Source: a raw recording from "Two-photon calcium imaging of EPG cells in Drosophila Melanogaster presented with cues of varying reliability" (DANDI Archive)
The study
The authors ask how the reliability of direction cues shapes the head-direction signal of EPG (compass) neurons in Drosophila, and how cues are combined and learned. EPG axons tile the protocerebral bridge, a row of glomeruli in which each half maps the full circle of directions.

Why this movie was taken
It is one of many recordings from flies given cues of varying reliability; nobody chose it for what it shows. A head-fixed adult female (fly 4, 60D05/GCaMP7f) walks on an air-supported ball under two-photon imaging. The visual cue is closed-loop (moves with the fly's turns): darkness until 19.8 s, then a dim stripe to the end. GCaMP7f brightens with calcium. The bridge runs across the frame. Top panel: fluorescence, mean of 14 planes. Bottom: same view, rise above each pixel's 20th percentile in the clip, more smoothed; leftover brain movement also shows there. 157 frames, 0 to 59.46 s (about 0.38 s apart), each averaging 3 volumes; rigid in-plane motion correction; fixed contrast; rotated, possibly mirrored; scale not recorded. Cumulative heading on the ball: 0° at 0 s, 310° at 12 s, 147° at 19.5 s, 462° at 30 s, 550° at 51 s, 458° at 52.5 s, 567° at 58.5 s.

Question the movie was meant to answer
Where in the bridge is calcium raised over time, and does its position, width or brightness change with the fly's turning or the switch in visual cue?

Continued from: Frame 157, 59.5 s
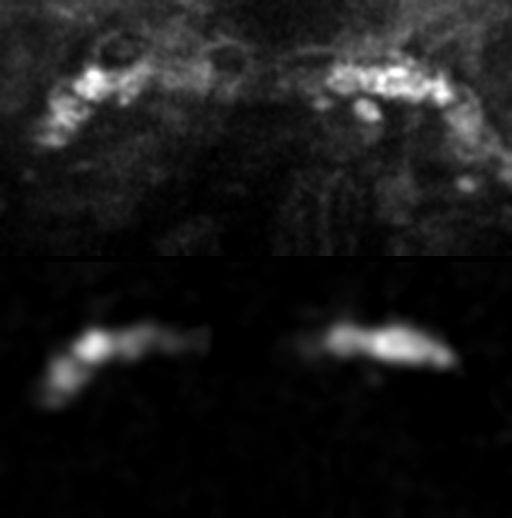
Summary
EPG neurons encode heading as one bump of activity on a ring, and each half of the protocerebral bridge repeats it. In other work, PEN neurons rotate the bump (PMC5440168), recurrent excitation and inhibition keep it compact, and ring neurons tie it to visual cues.

In darkness, calcium goes forward through the lateral tips and midline (0.4–3.4 s), holds until about 8.8 s while the fly slowly turns, and jumps forward by 9.9 s. It rocks, then swings backward to the wrap by 18.7 s as heading falls from 310° to 147°. After the stripe appears at 19.8 s, the bump goes forward by 22.5 s, flattens out and re-forms by 25.2 s in its 0 s glomeruli. It returns forward to the wrap by 29.3 s, rocks there until about 38 s and advances by 40.0 s. It peaks brightly at 42.7–44.2 s, swings back to the wrap at 46.5 s, advances to a very bright peak at 51.1 s and falls back by 53.0 s. After a wait it flattens again near 57 s and re-forms on the other side of the wrap, drifting backward to the end.

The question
The movie answers this partly. It clearly shows where calcium rises: paired peaks in the two halves (0, 51.1, 59.5 s), or both tips plus midline axons at the wrap (18.7, 30.5 s). Position follows turning: of 25 sampled heading changes larger than 20°, 22 match the bump's direction. The bump-to-heading offset is not fixed, drifting by up to about 100° in darkness and by similar amounts under the stripe; the largest mismatches are near 24 and 58 s. Peak brightness depends strongly on which glomeruli hold the bump. Faster turning goes only weakly with more total calcium and a broader bump.

The stripe causes no immediate jump, and median bump sharpness and total calcium are much the same before and after it. With one switch, any effect of the cue cannot be separated from turning.

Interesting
1. Twice (22.9–24.8 and 56.8–57.6 s) calcium spreads over nearly the whole bridge and the bump re-forms far from where it was, while total calcium does not collapse and sampled heading changes much less. Inhibition may briefly fail to confine the bump, or fast turns may be blurred by averaging and indicator decay. Confidence is high for the spread, low for the cause. Unaveraged volumes aligned with ball velocity would test it.

2. The brighter copy changes halves: at 0 s it is in the lateral group of one half and at 51.1 s in the outer bend of the other. The same glomeruli are bright or dim on each visit, in darkness and under the stripe, which suggests that glomeruli differ in EPG number, labelling, depth or drive. Confidence is moderate for the pattern and low for the cause. Comparing each glomerulus with a calcium-independent marker, plane by plane, would test it.

3. The bump holds for about five seconds in darkness (3.4–8.8 s) while heading rises by roughly 100°, then jumps only about 50°. Slow turns may drive PEN neurons too weakly to move a stable bump. Confidence is high for the lag in this clip and low for the cause. Bump speed against ball speed over many dark blocks would show whether slow turns are regularly missed, and imaging PEN neurons would show whether their drive is too weak.

